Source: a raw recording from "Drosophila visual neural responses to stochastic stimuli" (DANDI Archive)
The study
The authors altered ion channel expression in single cell types of the motion-detection circuit in the optic lobe of living Drosophila, and asked how the timing of excitatory and inhibitory inputs affects the speed tuning of the direction-selective T4 (light edges) and T5 (dark edges) cells.

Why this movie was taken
It is one of many recordings collected to compare T4/T5 responses between manipulated flies and controls. By its label, this female is a genetic control: cacophony (calcium channel) RNAi transgene with no target cell type. T4 and T5 express GCaMP6f, brighter when calcium rises. Left: fluorescence, fixed contrast. Right: dF/F against each pixel's 25th percentile in this clip, from -72.0% (black) to +489.4% (white), dim pixels damped. The clip covers 0 to 59.69 s, the first 780 of 12762 raw frames, 4 averaged per movie frame (about 0.31 s), at a stated 13 Hz (another header says 3 Hz, taken as an error). Scale and orientation are not recorded. The session included isolated bars, but stimulus identity and times here are not stored. Stripes or uniform flicker are probably stray stimulus light. Frames appear already motion-corrected; black margins and jumps can remain (85 raw frames were moved back). Smoothing and averaging hide fast or fine changes.

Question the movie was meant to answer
When, where and how strongly does calcium change in T4 and T5 of a control fly during a visual stimulus session?

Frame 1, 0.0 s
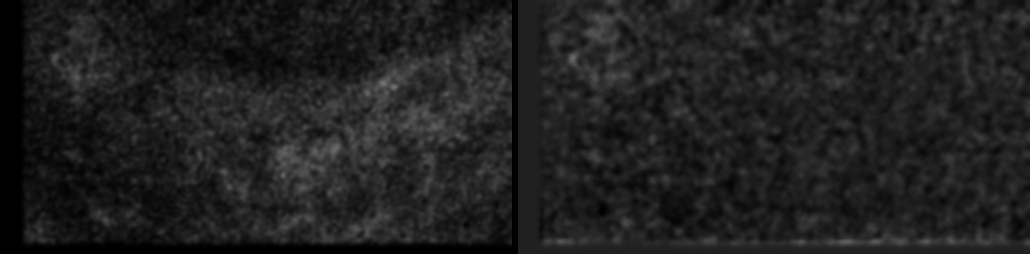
T4 and T5 neurons are where the fly's visual system first becomes strongly direction-selective. From other work, T4 dendrites in medulla layer 10 compare inputs about light edges, and T5 dendrites in lobula layer 1 do the same for dark edges. Each cell draws on neighbouring columns, where fast and slow excitation and inhibition arrive offset in space and time. Preferred motion depolarises the cell, while inhibition suppresses the opposite direction. Axons of both types end in four lobula plate layers, one per preferred direction. The wider study shifts input timing by altering channels in single cell types. This fly carries the cacophony RNAi without a target cell type, so it should show the normal circuit.

At the start the population is near resting calcium. GCaMP6f outlines a broad, dim, curved band of neuropil, probably packed T4/T5 processes, possibly lobula plate terminals, though one frame cannot assign the layer. The dF/F map is close to baseline almost everywhere, without the compact hot spots expected from columns driven by an edge. A small patch of processes apart from the band, at the upper left, sits slightly above its baseline, either weak activity or noise. Stimulus state is unknown, so this quiet could mean a blank screen or a pattern that drives these cells poorly.

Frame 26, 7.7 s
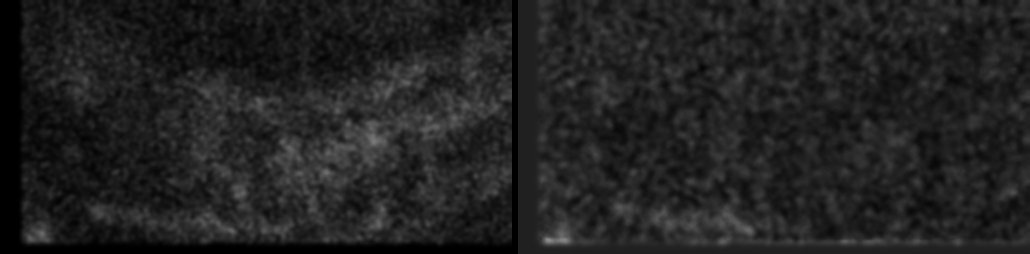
Small groups of T4/T5 processes have become active in turn, while most of the population stays near rest. From 0.6 s GCaMP6f brightens at one compact focus inside the band, on the right, with a weaker one in the strand above by 1.2 s and a faint trail below. The compact focus is strongest from about 2.2 to 4.3 s, at roughly twice its baseline added, and has lost more than half of that by 5.2 s. A separate, broader patch to its left is active from 4.9 s and gone by 6.2 s. The near alignment of the first foci across the band suggests processes of neighbouring columns at several depths, perhaps in different layers.

Such local responses could come from cells that view one place, or from spontaneous activity. Light scattered into unlabelled tissue stays flat throughout, so nothing here shows the display changing. The compact focus stays above half its peak for about four seconds, far longer than one GCaMP6f transient, which probably means sustained or repeated input, or slow calcium clearance.

The strip along the lower left brightens and persists, more like tissue shifting into focus than a calcium transient.

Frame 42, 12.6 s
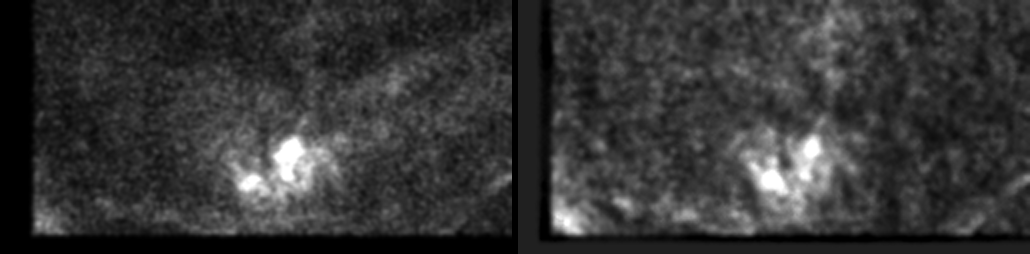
A wave of T4/T5 activity has started at the upper-left processes and is running rightward into the band. Before it, weak responses appear at the upper edge and in the strand around 9.2 s, and in the strand and a patch to its left at 10.5-11.1 s. Light scattered into unlabelled tissue rises over the same seconds, so the display probably brightened.

At 11.4 s calcium rises at the left edge of the field, at 11.7 s in the separate upper-left processes, at 12.0 s in the left part of the band, at 12.3 s in an oblique streak just beyond it, and by 12.6 s in two adjoining clusters low in the middle, several times above baseline. Each group largely falls as the next rises. T4/T5 processes are laid out retinotopically, so this is what a bar or edge crossing neighbouring columns should produce, each column depolarising and opening voltage-gated calcium channels as the edge arrives in a favourable order.

The frame at 12.0 s needed a large registration shift, but the order holds on both sides of it. Two other control flies show a wave in the same direction at about the same clip time, so a shared stimulus is much more likely than spontaneous activity.

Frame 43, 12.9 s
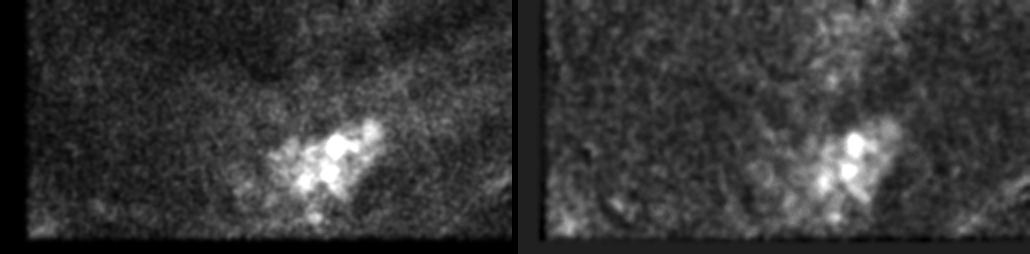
The rightward wave is passing along the T4/T5 band from one group of processes to the next. Within about 0.3 s the left cluster falls to about half its rise above baseline, while the bright group spreads to the right and recruits several new foci, including the compact focus, in tissue that was near rest. The dim landmarks at the lower left and right edge stay almost in place, so a sideways slip of the brain is unlikely to explain all of it.

The order continues the sequence from the upper-left processes, as expected when a moving edge leaves some receptive fields and enters the next. Faint activity also lies above the upper strand, near the top of the field. The strand itself stays close to rest, so whatever drives the band so strongly hardly drives its neighbour.

A halving in 0.3 s is within the range of GCaMP6f decay in neurons (roughly 0.3 s after short bursts in mouse or rat slices, PMC5138832), so the left cluster's input has probably stopped and no focus change is needed.

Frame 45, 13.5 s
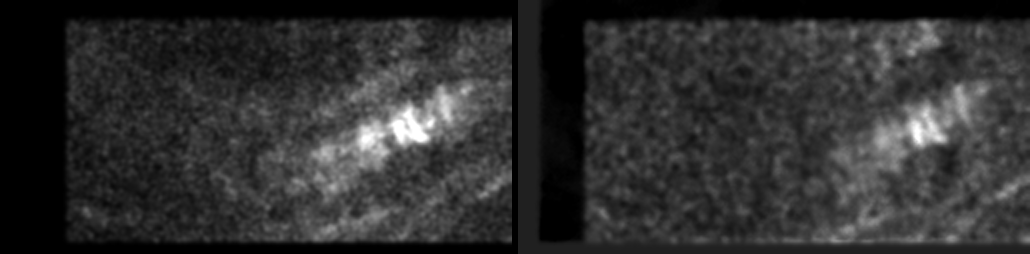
The wave of T4/T5 activity keeps travelling along the band, with calcium rising in processes further right while those behind it decline. Over the first 0.3 s the active group advances and its two brightest foci lose their compact shape, while the landmark at the right edge barely moves, so this step is probably real. By 13.5 s the peak lies further along, and the earlier tissue keeps only a faint tail, as expected if GCaMP6f signal outlasts the input to those columns. The steady advance supports an edge or bar sweeping across neighbouring receptive fields.

The last step is less certain in size: this frame needed a large registration shift, so brain movement may add to the apparent advance. The short parallel streaks across the band could be processes of adjacent columns, or motion distortion.

Processes above the upper strand, near the top of the field, are now moderately active too. The strand between them and the band rises only slightly, so these are probably a different group of columns or another layer rather than a spread of the band's signal.

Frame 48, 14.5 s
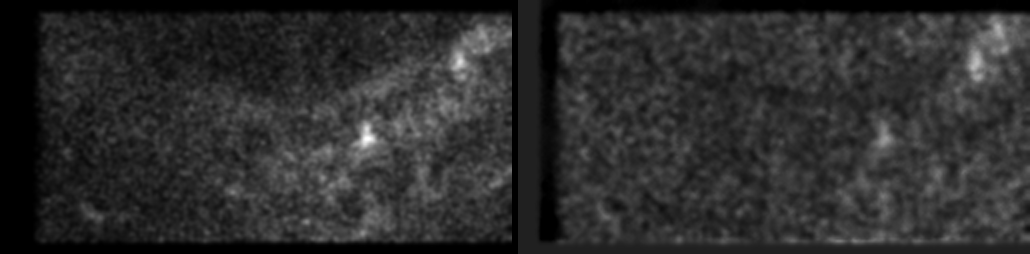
The wave of T4/T5 activity has reached the right end of the visible band. By 13.8 s the brightest pair of foci fades and the streak just to their right, already faintly active, takes over without changing place. Fixed processes brightening in sequence fit adjacent columns crossed by an edge, and make motion distortion a weaker explanation for the earlier streaks. By 14.5 s calcium has risen in two foci farther right again, where band and strand converge, which continues the same order.

The processes above the strand peak at 13.8 s and then fade, while the strand itself remains near rest. They are probably another group of columns, or another layer, reached by the same stimulus.

One compact focus in the band stays put and remains bright at about twice its baseline added, while its neighbours fall. It was also slow to fade at the start of the clip, so these processes probably receive longer input or clear calcium more slowly. The streaks halve in about 0.3 s, which GCaMP6f can follow, so a focus change is possible but not required, although the right-edge landmark also fades by 14.5 s.

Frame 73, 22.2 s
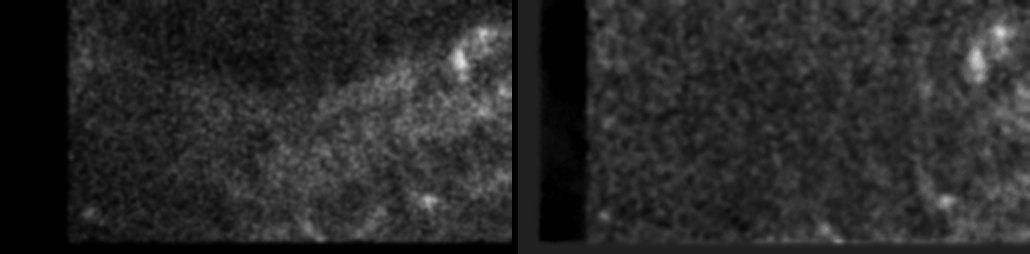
Different groups of T4/T5 processes keep taking turns after the wave, and some respond again at the same sites. The right part of the band stays moderately active to 16.0 s, with a streak across it right of the compact focus, so those columns still receive input after the wave has passed. Activity then moves to the far right, where band and strand converge: it peaks at the edge of the field around 16.6-17.8 s and lasts to about 19 s. The separate upper-left processes brighten from 17.8 s and peak at 19.4 s, a band cluster follows at 19.7-20.3 s, and all of these are fading by 20.9 s.

By 22.2 s the two far-right foci active at 14.5 s are active again, at the same places despite this frame's large registration shift. A low focus beneath the band also reappears. The repetition favours fixed groups of columns driven again.

None of this forms a travelling wave, and the strand itself stays near rest throughout. Scattered light stays raised and steady to about 20 s, so a bright but locally changing or static pattern is possible, as is spontaneous activity.

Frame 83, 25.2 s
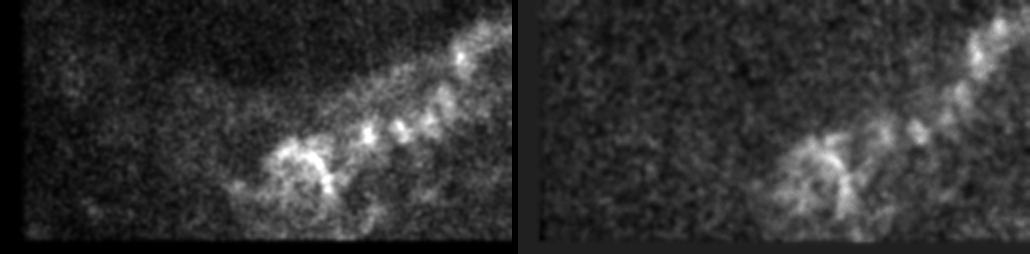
A second rightward wave is crossing the T4/T5 band, after about 1.5 s in which the two far-right foci stayed bright almost alone. By 24.0 s calcium is high in processes near the left edge of the field. The activity is then a diffuse patch in the left of the band at 24.3 s, a streak farther right at 24.6 s, a strong two-lobed cluster at 24.9 s, and an arc-shaped cluster reaching the compact focus at 25.2 s. This repeats the path and direction of the 11.4-14.5 s wave, as expected if an edge again crosses neighbouring receptive fields. Two other control flies show a weaker repeat in the same direction at about this time, which supports a stimulus.

The strand proper stays near rest as before, so the same sweep again drives the band far more than its neighbour.

At 25.2 s a row of separate foci links the cluster with the far-right pair. They are probably processes of adjacent columns whose input had already risen before the wave front arrived.

The far-right foci hold their places, arguing against sideways slip. A registration jump falls between 24.0 and 24.3 s, so only the first step is uncertain in size.

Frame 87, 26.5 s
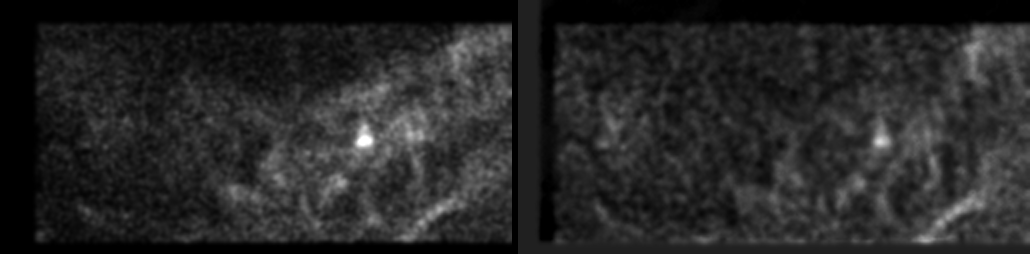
The T4/T5 response is dying down, ending at different times in different processes. The arc-shaped cluster loses most of its signal by 25.5 s, while the compact focus to its right rises further and stays bright through 26.5 s. The row beyond it merges into a broader patch at 25.8 s, then fades by 26.5 s as the far-right foci also weaken. Activity thus again shifts along the band in the earlier direction, as an edge leaving some receptive fields and entering others would produce, though the row and far-right foci were already active.

The compact focus outlasts its neighbours, as it did after the first wave, through either continued input or slower calcium clearance. Beads trail from it toward the lower left, perhaps swellings along one neurite or terminals of adjacent columns.

The arc falls by more than half in 0.3 s, at the fast end for GCaMP6f, so input to those columns must have stopped abruptly, or a small focus change contributed. The curved strip brightening at the lower right follows a large registration shift at 26.2 s, and is more likely tissue entering focus than a new response.

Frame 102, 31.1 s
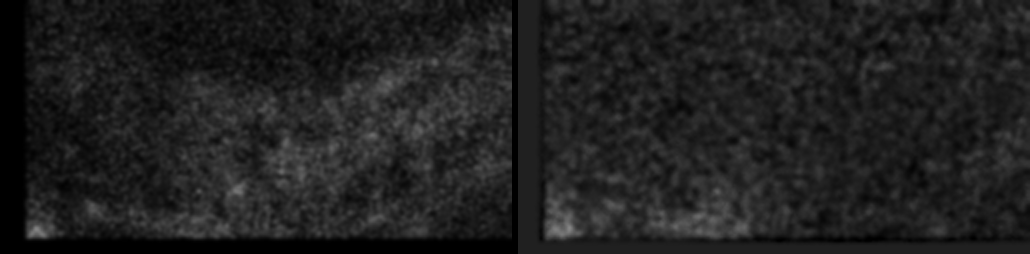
The T4/T5 population is settling back toward rest, at different rates in different processes. The compact focus declines slowly: it is still at about 70% of its peak rise at 27.7 s, has lost more than half by 28.6 s, and remains visible to 30.2 s before reaching baseline at 30.5 s. That outlasts GCaMP6f decay many times over, so these processes probably received input for longer than their neighbours, or clear calcium slowly. As excitation ends, calcium channels should close and pumps should remove the remaining calcium.

Weak activity also appears beside the focus and in the adjoining part of the strand at 27.7 s, and again in broader patches from 29.2 to 30.2 s, all gone by 30.5 s. This may be a weak response to a poorly placed or non-preferred stimulus, or spontaneous activity. Light scattered into unlabelled tissue has fallen to its level at the start of the clip, so the display is probably dim or blank and the quiet may be a gap between stimuli.

The lower-right strip fades as the field shifts, supporting a focus effect, and the lower-left strip again brightens and lingers like displaced tissue.

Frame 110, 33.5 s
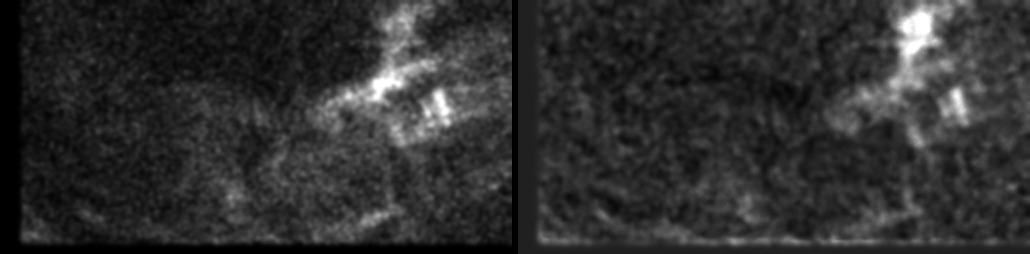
A large set of T4/T5 processes on the right has switched on within a few tenths of a second, after about two and a half seconds with nearly the whole population near rest. GCaMP6f is still quiet at 32.6 s and only faintly raised at the far right at 32.9 s. By 33.2 s it brightens in a streak across the band and in processes above the upper strand, where tissue had been dark. By 33.5 s both are stronger at nearly the same places, and the strand joins in, its signal extending leftward.

The shared onset suggests that many columns received excitation at almost the same time, perhaps from a long edge entering their receptive fields. The leftward extension runs against the earlier sweeps and might reflect another direction of motion, but two frames cannot establish that. Two other control flies also become active at about this clip time, which makes a stimulus more likely than spontaneous activity.

The paired streaks across the band, and a thin line running down from it, are probably individual neurites. The rim along the bottom brightens as the field shifts, so movement or focus probably adds to the change, though hardly explains the strongest foci.

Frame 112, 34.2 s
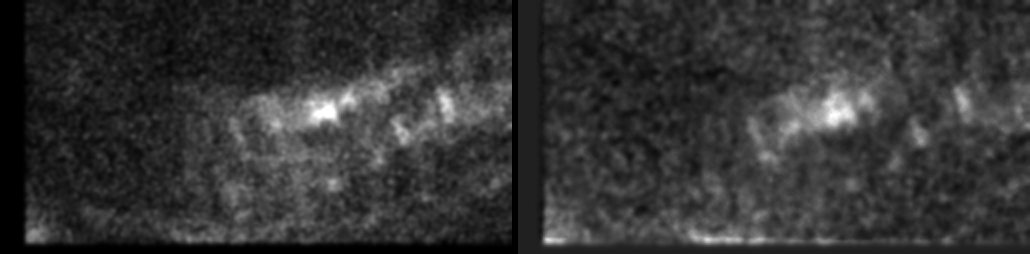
The T4/T5 activity is now sweeping leftward through the upper strand, opposite to the earlier waves in the band. The processes above the strand, brightest at 33.5 s, halve by 33.8 s as calcium surges at the strand's left end. By 34.2 s they are nearly silent, the strand's right part is declining, and signal reaches previously quiet tissue further left. An edge crossing neighbouring receptive fields in the other direction would produce this order.

The strand stayed close to rest during both rightward waves, with a rise of less than its own baseline, and now reaches about three times baseline added. The middle of the band did the reverse: it fired strongly in the rightward waves and barely rises now. So band and strand probably belong to layers with opposite preferred directions. In other flies each lobula plate layer holds T4/T5 terminals of one preferred direction, and two neighbouring layers prefer front-to-back and back-to-front motion (PMC5582866). Which layers these are cannot be assigned here.

The split is incomplete, because paired streaks in the right part of the band respond too. They hold nearly the same places and only weaken, so sideways slip cannot explain the wave.

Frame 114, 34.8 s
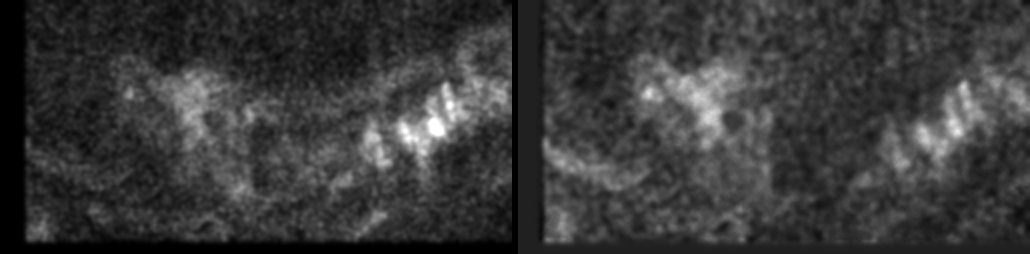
The leftward sweep has left the strand and is crossing the left shoulder of the labelled tissue, while T4/T5 processes in the right part of the band respond again. The strand focus is nearly gone by 34.5 s, leaving diffuse signal to its left; by 34.8 s calcium is high farther left still, in a patch that reaches toward, but has not yet entered, the separate upper-left processes. An edge continuing across retinotopic columns would give this order.

In the band, the compact focus joins at 34.5 s, after the streaks to its right had peaked at 33.5 and 33.8 s, so the first activity in the band also advanced leftward. The streaks to its right then brighten together by 34.8 s, probably as neighbouring columns that receive renewed or continuing input. This second rise does not form a clear rightward wave.

The band streaks hold roughly their places, so uniform slip is unlikely. However, dark, unlabelled gaps in the left patch change shape, the bottom rim vanishes and a straight vertical border appears, so focus, registration or stray light probably shapes part of the left signal.

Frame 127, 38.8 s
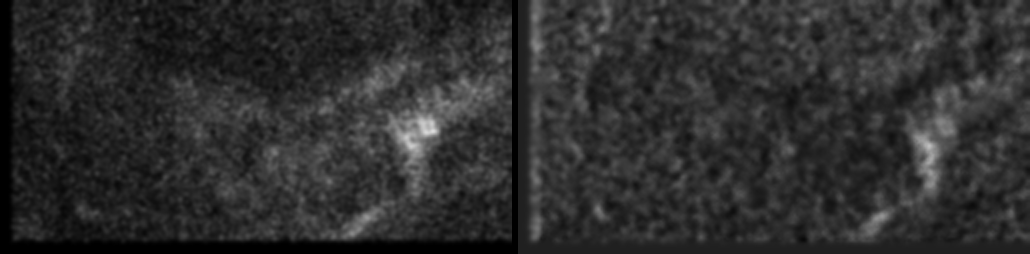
The leftward sweep finishes, while the band's T4/T5 processes hold a sustained response for several seconds before fading. The separate upper-left processes become active at 35.1 s, and by 35.4 s, with the patch to their right quiet, calcium is high there and up to the edge of the field; by 36.0 s that is gone too. This completes the leftward order, supporting an edge crossing neighbouring receptive fields.

The band's parallel streaks stay bright to 37.5 s, except the leftmost, which fades earlier. They decline gradually by 38.8 s, too long for one GCaMP6f transient, so those columns probably received continued or repeated input after the edge had passed.

A curved process now runs from the band to the lower edge, probably a neurite bundle; a fainter version of it was visible at 17.5-17.8 s, when this part of the band was also weakly active. It outlasts most streaks, so it may simply lie in focus. A below-baseline strip beside the band at 36.9-37.5 s also suggests displaced tissue, so not all the sustained dF/F is calcium.

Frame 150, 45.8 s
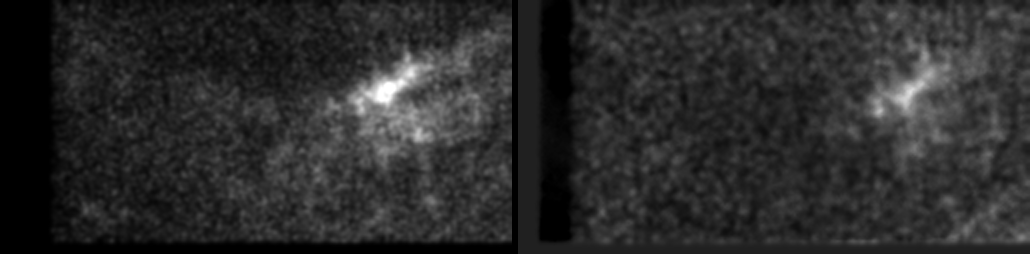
The T4/T5 population returns to rest, and then a second leftward sweep begins at the right edge of the field. The band's sustained response weakens after 40.0 s and is almost gone by 42.5 s, as expected once excitation ends and calcium is cleared. The curved process fades with it while the strand's resting outline stays visible, which favours a neurite bundle sharing the band's calcium rise, though a local focus change remains possible.

During the quiet, weak signal appears at the upper edge and low in the left of the band around 42.5-43.7 s, and in the separate upper-left processes at 43.4-43.7 s, flickering there to 44.9 s. This may be a poorly driven response or spontaneous activity.

At 45.2 s calcium rises at the far right, where band and strand converge. By 45.5 s those foci are bright and others along the right half of the strand have joined; by 45.8 s the strand itself is strongly active and the far-right foci are fading. This is the same direction as the sweep that began at 33.2 s, about 12 s earlier. The frame at 45.8 s needed a large registration shift, but the strand was already visible at rest, making focus alone unlikely.

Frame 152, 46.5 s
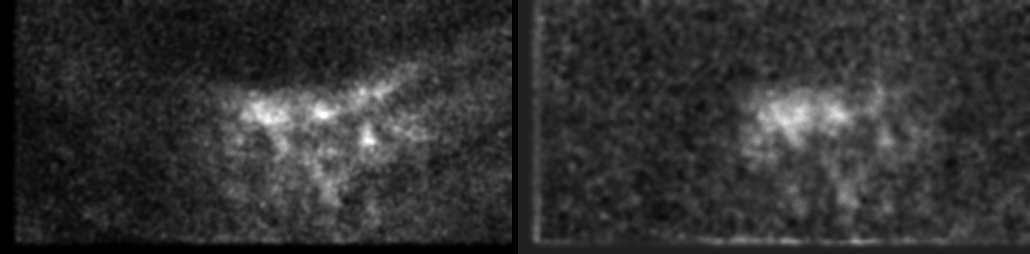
The upper strand's T4/T5 processes keep firing in sequence leftward, carrying on the sweep that entered from the far right. By 46.2 s calcium surges in a compact focus at the strand's left end, near rest 0.3 s before. By 46.5 s a broader patch farther left is active while the strand's right part dims. This repeats the order at 33.2-34.8 s, as expected if an edge crosses neighbouring receptive fields the same way again. Two other control flies show a leftward wave at the same clip time, so a repeated spontaneous wave is unlikely.

The left-end focus holds its place as the patch beyond it lights up, so sideways slip does not explain the advance. The middle of the band below rises only weakly, far less than in the rightward waves. Its compact focus is the exception and climbs steadily, and signal also reaches a process lower down, probably neurites or terminals of columns driven in parallel.

The strand's right part loses about two thirds of its signal in 0.3 s. That is at the fast end for GCaMP6f, so a focus change may add to a real, abrupt end of input.

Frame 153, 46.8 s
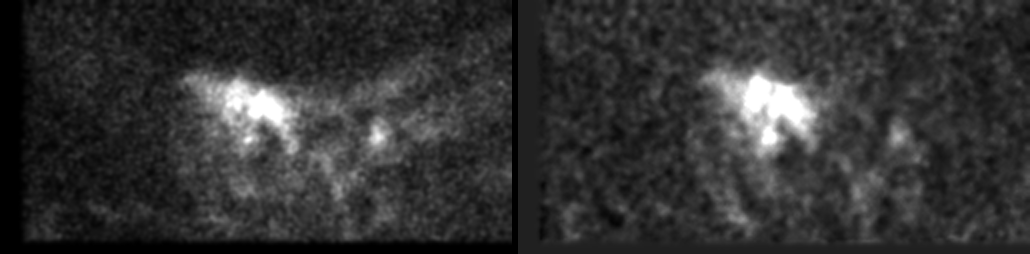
The leftward sweep has passed from the strand to the T4/T5 processes beyond its left end, which now give the most extensive strong response of the clip so far. The broad patch that was moderately active at 46.5 s surges within 0.3 s past the top of the dF/F scale. It resolves into two large clusters and a smaller one below, with weaker signal tapering farther left. These are probably groups of neighbouring columns excited together as an edge enters their receptive fields, opening voltage-gated calcium channels.

The strand's left-end focus, bright at 46.5 s, is down to about a third, and the lower process has faded. The compact band focus persists. The field slips slightly rightward, opposite to the wave, so displacement cannot explain the advance. A short process hanging from the patch persists, suggesting that the same tissue brightened.

The rapid handover is what an edge leaving one set of columns and reaching the next should give. The fall in the strand is at the fast end of GCaMP6f decay, so a slight focus change could exaggerate it.

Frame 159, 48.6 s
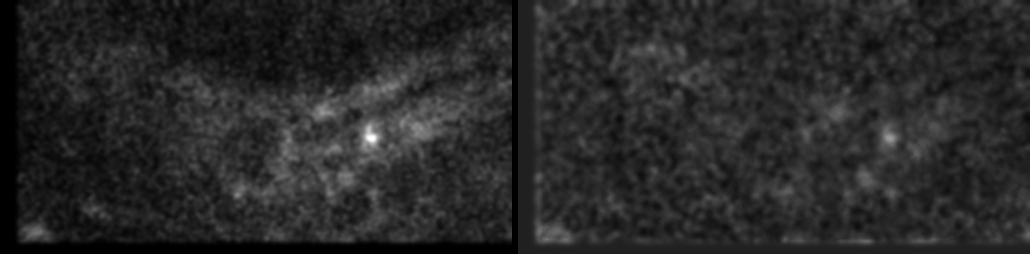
The leftward sweep runs out at the edge of the field, and most T4/T5 processes return to rest. By 47.1 s the two large clusters have dimmed and calcium peaks at the patch's left tip. Weak signal then reaches the separate upper-left processes at 47.4 s and the field's upper-left edge at 47.7 s, before fading by 48.0 s. This repeats the order at 34.8-35.4 s, strengthening the case for the same moving edge crossing neighbouring receptive fields again.

As the patch dims, a thin process with a swollen end links it to the small cluster below, so that cluster is probably part of a neurite rather than a separate column.

The compact band focus instead holds its place in the tissue and peaks around 47.1-47.7 s, then declines slowly. It has now outlasted its neighbours after several responses, whichever way the sweep ran, which points to longer input or slower clearance there. The patch collapses within two frames while the strand's resting outline sharpens, so a focus change may contribute to an abrupt end of input. Faint signal near the strand's left end at 48.6 s is too weak to call a new response.

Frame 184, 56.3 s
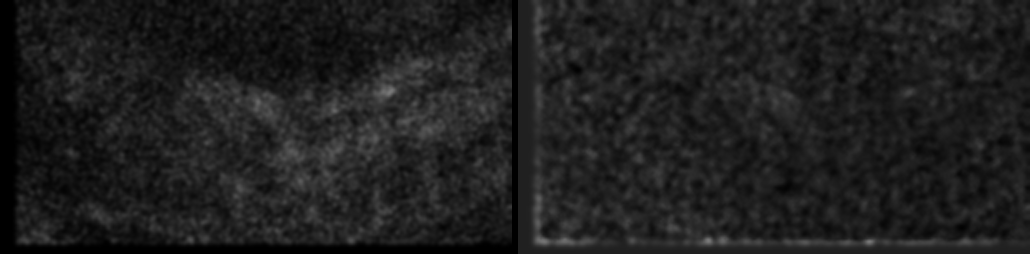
The T4/T5 population gives one more moderate, widespread response and then settles into several seconds near rest. From 48.9 s calcium rises across the left and middle of the band and around the strand's left end, strongest at 49.2 s; by 49.5 s a branching process beneath the middle of the band stands out. The faint signal at 48.6 s may therefore have been its start. This process lies left of the curved one that was bright around 38 s, so it is probably a different neurite or bundle, serving columns farther along the band.

By 51.1 s nearly all of this is gone, as expected once excitation ends and calcium is cleared. The compact focus lags again: it stays well above baseline to about 50.5 s and returns to its level at the start of the clip only after 52 s. A weak patch at the strand's left end at 52.3 s is brief, perhaps spontaneous.

Light scattered into unlabelled tissue falls back to its starting level by about 50 s and stays there, so the quiet to 56.3 s is probably a gap between stimuli. The lower-left streaks at 52.3-53.8 s again look like displaced tissue.

